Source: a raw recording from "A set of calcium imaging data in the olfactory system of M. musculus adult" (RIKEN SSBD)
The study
Two-photon GCaMP imaging in living adult mice, at several stages of the olfactory system, compares activity during nasal airflow (natural breathing, artificial sniffing or continuous flow) and during odors at several dilutions.

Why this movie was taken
It is one recording of a series with benzaldehyde, labelled 1:100000, here under continuous nasal airflow instead of sniff pulses; a companion recording uses periodic airflow, one artificial sniff per 0.6 s. Odor, dilution, airflow and cell type (mitral/tufted cells, dendrites in glomeruli) are inferred, mostly from file labels. The GCaMP variant is not recorded. Both panels show the same 509 x 24 µm strip (0.66 µm per pixel). Top: gray fluorescence. Bottom: dF/F against the mean of 41-46 s, blurred by 4 µm: black no change, red +30%, yellow +80%, white +150% or more, blue -25%, cyan -50%. The 188 frames, each the mean of 3 scans, are 0.106 s apart and cover 41.0-60.8 s of a 315 s recording. Stimulus times are not recorded; the first of six odor presentations is inferred at about 48 s, and the odor may be pulsed. Detector offset, motion and bleaching are not corrected.

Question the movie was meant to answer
Does fluorescence along the strip change around the inferred odor time under continuous airflow, and if so where, when and in which direction?

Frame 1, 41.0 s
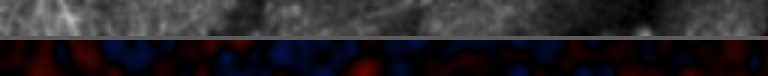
The strip probably crosses several glomeruli of the olfactory bulb, where the apical dendritic tufts of mitral and tufted cells carry GCaMP, a reporter that brightens as calcium enters active dendrites. In each glomerulus, axons from nose sensory neurons sharing one odorant receptor release glutamate onto these tufts. Periglomerular and short-axon cells inhibit the tufts and the incoming terminals, so an odor can excite some glomeruli and suppress others. From other work, many of these sensory neurons also respond to air pressure, and sniffing normally delivers input in rhythmic bursts. Continuous airflow removes that rhythm, so the experiment asks how benzaldehyde, expected near 48 s, changes activity on top of a steady mechanical drive.

For now the tissue appears to be at its pre-odor baseline. Finely textured neuropil forms broad patches, with a brighter process, perhaps a thick dendrite, near one end; the dim gaps may be borders between glomeruli or vessels shading the tissue. The dF/F map shows only weak, small rises and dips, mixed within the same patches, with no whole glomerulus changing together. These could be spontaneous dendritic activity, but shot noise or slight motion would look the same in one frame. Baseline also does not mean silence: steady firing under airflow would be hidden in the reference.

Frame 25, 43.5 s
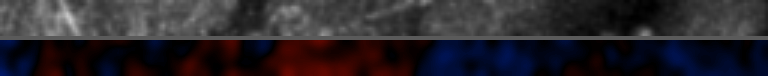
Before any odor is expected, each glomerulus already fluctuates as a unit. The patch in the middle of the strip, roughly 100 µm across and so within the range of mouse glomeruli (median about 78 µm [PMC12686850]), dips to about -8% at 41.3-41.5 s, rises to about +13% over its left half at 42.9-43.0 s and is still weakly positive. Its right-hand neighbor peaks alone at about +13% at 42.2 s and is now about -5%, with the change of sign close to the dark border between them. The two halves of each patch rise and fall together (correlation about 0.9), while patches across a border share little.

Tufts in one glomerulus share sensory input and are coupled by gap junctions and glutamate spillover, as known from other work, so spontaneous or airflow-driven bursts could raise their calcium together; in awake mice, elements of one glomerulus also share their resting activity level [PMC13116878]. Shot noise would not tint a whole patch, a brightness change would be common to all patches, and the tissue stays aligned sideways to about 0.3 µm. A slight axial shift is not excluded. Swings of this size are the baseline an odor response must exceed.

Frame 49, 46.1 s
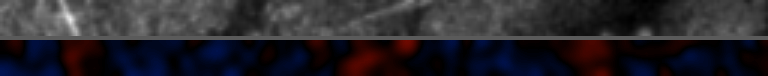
The glomeruli remain at their pre-odor baseline, with small fluctuations that mostly reverse within about half a second and no sustained rise or fall. The left patch swings alone from about +12% at 43.9 s to -8% at 44.9 s. The left half of the middle patch falls to about -9% at 44.3-44.4 s, reaches +9% at 44.7 s, drops to -6% by 45.1 s and is near zero now. Its right-hand neighbor has the opposite sign at 43.5 and 45.2 s but the same sign at 44.4 and 44.8 s, which gives no sign of steady mutual inhibition.

The thin oblique process in the middle patch, probably a dendrite, brightens from 46.0 s together with the dim neuropil around it, by about 5% over that half of the patch and 10-13% along the process. The tissue stays aligned sideways to about 0.3 µm, and the other patches do not follow, so calcium in this dendrite fits at least as well as a shift through focus. A thin process is the structure most sensitive to an axial shift, so that remains possible. A convincing odor response would have to last longer or clearly exceed these swings.

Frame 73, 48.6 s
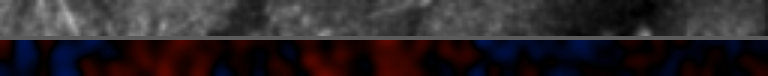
No glomerulus has begun a clear odor response by 48.6 s; the patches keep making brief, independent swings. The left half of the middle glomerulus dips to about -9% at 47.3-47.4 s, recovers by 47.6 s, dips again to -6% at 47.8-48.0 s and to -10% at 48.3 s, and is weakly positive now. Its right-hand neighbor peaks at about +10% during the first dip, but turns negative at 47.5 s, is weakly positive at 47.8-47.9 s and falls to -7% by 48.5 s, so it holds no lasting opposition to the middle patch. The left patch rises to +9% at 48.0 s and falls to -10% at 48.3 s, this time with the middle one.

These reversals, each within a few tenths of a second and bounded by single glomeruli, look like ongoing baseline activity. In anesthetized rats mitral and tufted cells keep firing when the olfactory nerve is blocked [PMC3166066], so the swings need not come from the nose; brief periglomerular inhibition or spontaneous tuft bursts would serve. The weak rise of about 4-5% now in the left and middle patches is no larger than earlier swings.

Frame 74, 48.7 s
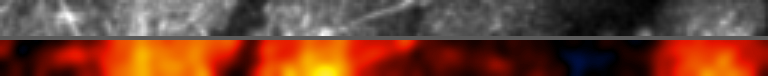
Three glomeruli switch on almost together, in what is probably the first benzaldehyde response. Between 48.6 and 48.7 s, calcium signal jumps by roughly 50-60% in the left patch, about 55% in the left half of the middle one with spots near 80%, and about 40-55% in the far-right one, far beyond any baseline swing. The middle patch's right-hand neighbor rises only by about 9%, and the dark zone beyond it does not rise.

Sensory axons probably released a synchronized burst of glutamate, depolarizing the tufts and opening calcium channels and NMDA receptors; GCaMP's own kinetics would make the start of spiking slightly earlier. The thin oblique process lights up along its length by about 30% while the dim tissue beside it changes little, so it is probably a dendrite joining the burst, and a compact bright body at the fork in the left patch rises by a similar amount. Selectivity fits different receptor inputs, although a pressure step from an odor valve could also recruit particular glomeruli. The 4-5% rise in the left and middle patches at 48.6 s may have been the response's foot, but it was within the baseline range and the far-right patch showed none.

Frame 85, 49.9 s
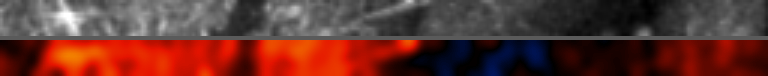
The excited glomeruli fire in two synchronized bursts rather than holding a plateau. Calcium signal peaks at about 49.0 s, averaging +140% over the left patch and the left half of the middle one and +98% far right, falls to about +35-40% by 49.4 s, peaks lower near 49.6 s (about +120%, +120% and +80%) and is now about +30% (left), +35% (middle) and +15% (far right). The middle patch's right-hand neighbor joins both bursts at about +40% and +35%, then returns to baseline.

The peaks are about 0.64 s apart. Pulsed odor delivery, which the record allows, or the animal's own breathing could pace glutamate release even under continuous airflow. The weaker second burst may reflect presynaptic inhibition, for example through GABA-B receptors on sensory terminals, or receptor adaptation. Calcium halves in about 0.2 s after the second peak while the tissue stays in place and the dark zone changes by only a few percent.

The oblique process brightens by over 100% in the first burst, so it is an active dendrite. A compact bright body across the fork in the left patch, with short processes, peaks about 0.1 s after the neuropil and still holds about +50%. It is probably a cell body or thick dendritic trunk, whose larger volume fills and clears calcium slowly.

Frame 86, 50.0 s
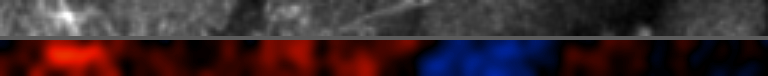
The second burst is ending: the excited tufts lose most of their remaining calcium signal within 0.1 s. The left patch falls from about +30% to +5%, the left half of the middle one from about +35% to +11%, and the far-right one is back at baseline. Glutamate release has probably paused, so calcium channels close and pumps clear the dendrites. The fall is smooth from the peak at 49.6 s and similar in the three glomeruli, as expected of calcium decay, and the tissue shows no sideways shift.

The bright body at the fork still holds about +35%, which supports slow clearance from a larger volume.

The middle patch's right-hand neighbor dips to about -10% across its width, stopping near the glomerular border. Periglomerular or short-axon inhibition could be cutting its tonic activity under airflow. However, earlier baseline dips there reached about -8%, so the dip is barely outside its normal range. One that lasted well beyond those swings would favor inhibition.

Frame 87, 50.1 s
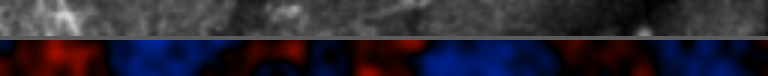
The excited glomeruli begin to undershoot as the second burst ends. Within 0.1 s, the left patch goes from about +5% to -8%, the far-right one to -5%, and the left half of the middle one to baseline, split into weakly positive and negative islands. The right-hand neighbor stays near -9%.

Dendrites can dip below reference only if they carried calcium at baseline, so tonic firing under airflow may have paused, through a gap in sensory input, shared inhibition or afterhyperpolarization. The left patch passes through its reference without slowing, as if calcium were decaying toward a new, lower level rather than back to its old one.

Because dips now include a strongly excited glomerulus, the neighbor's dip is weak evidence for selective lateral inhibition. The bright body at the fork also halves, to about +15%, so it clears a few tenths of a second behind the neuropil rather than holding its calcium.

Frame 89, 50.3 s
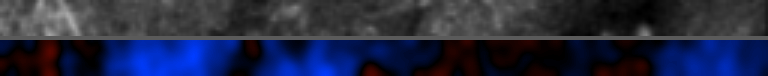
The three glomeruli that the odor probably excited now sink further below baseline, while their weakly responding neighbor recovers. From 50.1 to 50.3 s, calcium signal falls from about -8% to -19% over the left patch, from baseline to about -13% over the left half of the middle one, and from -5% to -12% far right. The neighbor climbs from about -9% to baseline.

An undershoot confined to the strongly excited glomeruli suggests a cost of their own bursts: presynaptic inhibition of sensory terminals, periglomerular feedback or afterhyperpolarization could suppress the tonic dendritic calcium held under airflow. The depth exceeds any earlier dip in the left and far-right patches, ends at their borders, and comes with no sideways movement of the tissue, so a real loss of activity is likelier than a focus shift, though small axial drift is not excluded.

The neighbor's dip lasted only about 0.3 s, so the case for lateral inhibition there is weak. The bright body at the fork has lost its excess.

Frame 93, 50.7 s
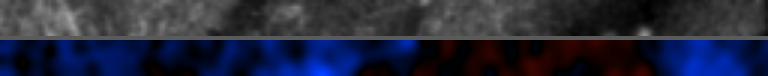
The three odor-excited glomeruli stop undershooting in step, while their weakly driven neighbor rises briefly. The left patch's calcium signal holds at about -16 to -19% until 50.5 s, then recovers to about -4%. The left half of the middle patch stays near -12 to -15%, and the far-right one eases to about -5% before sinking again to -13%.

Presynaptic inhibition or afterhyperpolarization could wear off at different rates in each glomerulus, with ordinary spontaneous swings riding on top. Reduced tonic activity is most convincing in the middle tuft, where the deficit has lasted about 0.5 s without a break and is deeper than nearly all its baseline dips. The oblique dendrite is also about 10% below reference, and the bright body at the fork has gone from its late excess to about -10 to -14%, so the suppression reaches the larger processes as well.

The middle patch's right-hand neighbor reaches about +9% at 50.4-50.5 s, then falls close to baseline. This could be release from inhibition, but it is no larger than its pre-odor swings.

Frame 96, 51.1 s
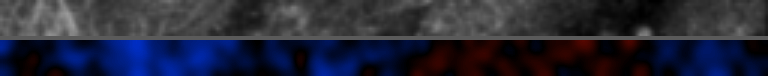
The odor-excited glomeruli fire no third burst. The first two peaked about 0.64 s apart, so a regular rhythm would have brought another near 50.2 s, when these patches were instead sinking below baseline. Glutamate release has probably stopped or adapted, leaving the tufts to recover unevenly. The far-right glomerulus's calcium deficit shrinks from about -13% to -6 or -7%, and that in the left half of the middle one from about -12% to -3% at 50.9-51.0 s and -6% now. Both fit gradual return of tonic input or fading inhibition.

The left patch reaches about +2% at 50.9 s, then drops to -13% at 51.1 s. The whole patch moves together and its neighbors do not follow, as in its pre-odor swings, so brief bursts and pauses of this glomerulus seem to have resumed around a lower mean.

The weakly driven neighbor climbs again to about +9% at 51.0 s, then falls to +3%, still within its baseline range, so neither rise needs a release from inhibition.

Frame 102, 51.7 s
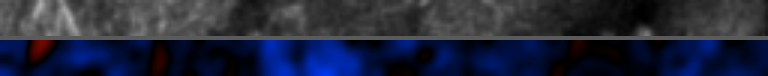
The odor-excited glomeruli still fire no new burst, and their recovery is out of step. The left patch's calcium deficit is about -14% at 51.2 s, halves by 51.3 s and is close to baseline by 51.4-51.7 s, while the far-right one eases to about -5%. Both fit returning tonic input or fading inhibition.

The weakly driven neighbor climbs to about +11% across its width at 51.3 s, then falls to about -5% by 51.5 s and -7% by 51.6 s. Its excited neighbors do not join, and the swing is the size of those before the odor, so a weak local burst followed by a pause is enough to explain it.

The middle patch's left half sinks again, to about -14%, while its right half stays near -5%. The left half is the part that filled during the odor bursts; on the right only the oblique dendrite lit strongly. The deeper deficit therefore sits in the dense, strongly driven tuft, as expected if the suppression follows from its own burst.

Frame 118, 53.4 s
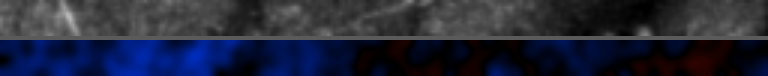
The glomeruli fire no further large burst, more than 4 s after the response began, so sensory drive has probably ended or adapted. What remains is a small calcium deficit confined to tissue the odor had excited, with spontaneous swings on top. From 51.8 to 53.4 s it averages about -6% in the left patch and around the fork, -7% in the left half of the middle one and -5% far right, but only about -1% in the weakly driven neighbor and the dark zone. Uniform bleaching or drift would not spare those two, so lingering inhibition or reduced tonic input is likelier, although brighter tissue could bleach slightly more.

The swings continue: the left patch goes from about -7 to -11% at 52.2-52.7 s to near baseline at 53.0 s and -13% at 53.4 s. The middle patch's deficit covers its full width at 52.2 s. At 53.1 s its right half, with the oblique dendrite, rises to about +7% and the neighbor to about +4%, then both fade. A brief shared input is possible, though these two did not usually move together before the odor.

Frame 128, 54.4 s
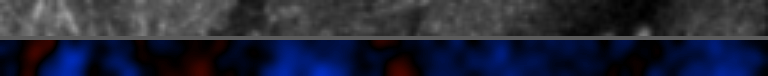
The glomeruli show no new odor burst, only a brief weak rise that soon reverses. At 53.5-53.6 s the left patch climbs from about -13% to +4%, while the middle patch's right half and its weakly driven neighbor reach about +3 to +5%. By 53.9 s nearly all of this tissue is weakly below reference, with little change in the dark zone. Brief shared sensory input is possible, because these patches move more in step here than before the odor; a small axial shift could also be common to them, but the tissue does not move sideways.

The middle patch's left half, the strongly driven tuft, stays at about -4 to -12% throughout, even during that rise. Its deficit therefore persists about 5 s after the response began, while its right half and the neighbor are within a few percent of reference, which fits lasting suppression of tonic activity in the dense tuft.

The far-right glomerulus slips again to about -8%, so its earlier recovery was not final.

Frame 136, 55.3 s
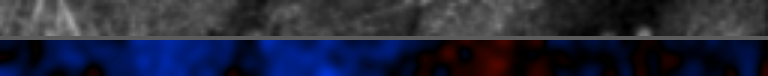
The glomeruli still fire no odor burst, but the middle patch and its weakly driven neighbor briefly swing in opposite directions across their border. The neighbor is at about +5% at 54.7 s and +3% at 54.8 s as the middle patch's left half sits near -11%. By 55.0 s the neighbor falls to about -10% and that half returns to about -3%; at 55.2 s both reverse, to about +5% and -12%.

Alternating sensory input or mutual inhibition could do this. However, the sign pairing over these few swings is not kept earlier in the recording, where the two patches move independently or together, so chance overlap of two spontaneous rhythms is a sufficient explanation. Each swing spans one glomerulus and stops at the border, which fits local activity better than movement of the whole tissue.

The middle patch's near-recovery argues against bleaching alone, but its mean stays lowest of the four, as after the burst. The far-right glomerulus regains near-baseline calcium signal by 54.8 s, while the left patch ends near -12%.

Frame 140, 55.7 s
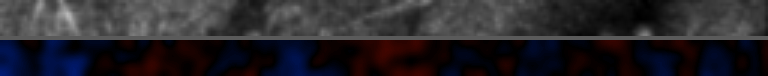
The glomeruli still fire no odor burst; a weak rise in the right half of the middle patch comes and goes within about 0.4 s. The gain starts along the oblique dendrite at 55.4 s, averages about +10% over that half at 55.5-55.6 s, with up to +20% near the border, and drops to +4% by 55.7 s. The neighbor stays close to baseline. This half of the patch and the dendrite have risen and fallen together since before the odor, and the dendrite lit strongly in the odor bursts, so a brief spontaneous calcium event in it is the likelier reading; a thin process moving into focus could look similar.

The left patch beyond its fork dips to about -16% at 55.4 s, then climbs in steps to about +2%, while tissue around the fork stays near -5%. The dip is about as deep as the undershoot after the bursts, so not every later dip can be credited to the odor, and the full recovery argues against fixed suppression or bleaching alone.

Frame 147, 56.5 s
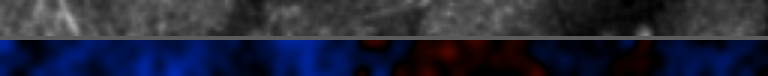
The glomeruli still fire no odor burst; several dim together, recover, and then diverge. At 55.9-56.1 s the weakly driven neighbor and the far-right glomerulus each dip to about -7 or -8%. By 56.2 s both return to around baseline or above, while the left patch beyond its fork reaches about +7%. A brief pause in shared drive followed by weak glutamate release could do this, but swings this small also arise independently in each patch.

The left patch then falls from about +3% to -10% in one frame at 56.5 s, together over its whole width. The far-right glomerulus falls to about -6% too, but the neighbor rises to about +3%. Moving first with the left patch and then against it, the neighbor shows no steady inhibitory pairing.

Tissue around the fork and the middle patch's left half stay mostly below reference, averaging about -5 to -6%. The neighbor and dark zone stay near reference, so lower tonic input or lasting inhibition in the tissue the odor excited fits better than uniform bleaching.

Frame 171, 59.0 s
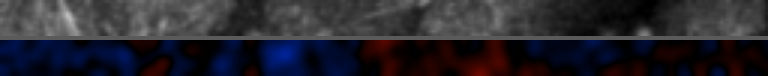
The glomeruli still fire no odor burst, about 10 s after the response began, and each keeps its own weak rhythm. At 57.6 s the left patch beyond its fork reaches about +11%, while the middle patch's left half sits near -9% and the weakly driven neighbor near -4%. By 58.0-58.3 s the left patch falls to about -9 to -13%, as the middle patch's right half and the neighbor rise to about +4 to +6%. The neighbor drops to -9% at 58.5 s and is weakly positive again at 59.0 s, while at 58.9 s the left patch (+9%) and the whole middle patch (about +5%) rise together.

Because opposite swings and shared ones alternate, these look like independent spontaneous bursts and pauses rather than mutual inhibition or a return of the odor rhythm. The tissue remains aligned sideways, so movement along the plane does not explain them.

The middle patch's left half nears baseline at 56.9-57.0 s and again at 58.1 s, then dips each time, so its deficit is a lowered average around which activity still fluctuates, and bleaching alone cannot explain it.

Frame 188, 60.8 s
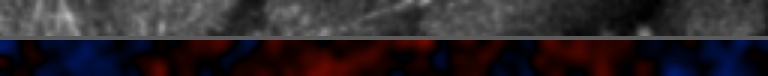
The glomeruli end the recording with no new odor burst, and the middle patch's calcium deficit lifts. Its left half stays near -6 to -12% from 59.8 to 60.4 s apart from a brief -4%, returns to about +1% by 60.5 s and reaches +5% at 60.8 s, with the right half at about +4%. Returning tonic input or fading inhibition could do this, but similar brief recoveries reversed before, so a last swing is not proof that suppression has ended. Tissue around the fork has also drifted back, from about -6% in the first seconds after the bursts to about -2% on average since 59 s.

The far-right glomerulus rises to about +4% at 60.2-60.5 s, then falls to about -4%, opposite to the middle patch. The weakly driven neighbor shows no rise near 59.8 s, and no patch shows the 0.64 s rhythm of the odor bursts.

Only the selective bursts of 48.7-50 s stand well above these swings. Under continuous airflow, benzaldehyde probably drove a brief response; whether the odor ended or its receptors adapted remains unknown.

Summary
In each glomerulus, sensory axons sharing one odorant receptor excite mitral and tufted dendrites, while local interneurons restrain both. GCaMP reports the resulting dendritic calcium; the cell type here is inferred. From 41 to 48.6 s, the presumed glomeruli showed only weak swings of up to about 13%, mostly reversing within half a second. Each swing filled one patch and was largely independent of the next, with no sideways tissue movement, so they are probably spontaneous activity. At 48.7 s the left, middle and far-right patches switched on almost together, probably through synchronized glutamate release. Calcium signal averaged about +140% in the left patch and the middle tuft and +98% far right at 49.0 s, fell to about +35-40% by 49.4 s and peaked lower at 49.6 s. An oblique dendrite in the middle patch and a compact body in the left patch joined. The middle patch's right-hand neighbor reached only about +40%. By 50.3 s the strongly excited patches had dropped to about -12 to -19%. A deficit of a few percent then outlasted the bursts by several seconds in the excited tissue but not in the neighbor. No further large burst followed through 60.8 s.

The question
Largely answered. Fluorescence clearly rises near the inferred odor time: three patches brighten from 48.7 s in two bursts, peaking at 49.0 and 49.6 s, while the neighbor changes less. The 49.9 s frame still shows this selectivity, against the mixed baseline at 41.0 s. The rise far exceeds every other change in the movie. A decrease follows at 50.1-50.7 s in the same patches; single later dips, as at 55.4 s on the left, are nearly as deep, but the companion recording of this strip shows the same undershoot and lasting deficit after its own bursts, which supports a real decrease. With one presentation, no recorded valve time and no odor-free control, the movie cannot separate benzaldehyde from an airflow step. Slight axial drift is not excluded.

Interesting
1. Two bursts about 0.64 s apart, the second weaker, occurred under continuous flow. The companion, with one airflow pulse per 0.6 s, shows two bursts about 0.63 s apart, yet its baseline also swings with the airflow in all glomeruli, a rhythm absent here. Pulsed odor delivery therefore seems the likeliest pacemaker, with adaptation or presynaptic inhibition shrinking the second burst. The bursts are certain, their cause is not. Record respiration and valve timing, compare all six presentations with odor-free air, and image sensory terminals.

2. The strongly excited patches undershot together and, especially left and middle, stayed slightly low for seconds, while the neighbor and dark zone stayed near reference. This could reveal tonic activity under airflow that is silenced by each glomerulus's own feedback. Confidence is moderate, because it repeats in the companion; faster bleaching of brighter tissue is the main rival. GABA receptor blockers or electrical recordings would test inhibition.

3. The neighbor reached about +40% here but about +110% in the companion, while the left and middle patches were similar in both. Airflow pulses may boost weakly driven glomeruli more than strong ones, or the strong ones may saturate. Confidence is low with one trial each; repeats at several dilutions would test it.

4. The compact body at the fork peaked about 0.1 s after the neuropil and lost its excess by about 50.3 s, slightly later than the tufts. A cell body or thick dendrite may fill and clear calcium slowly, or belong to a differently timed cell. Confidence is moderate, since the companion shows the same delay. Sparse labeling with faster volumetric imaging could distinguish these.

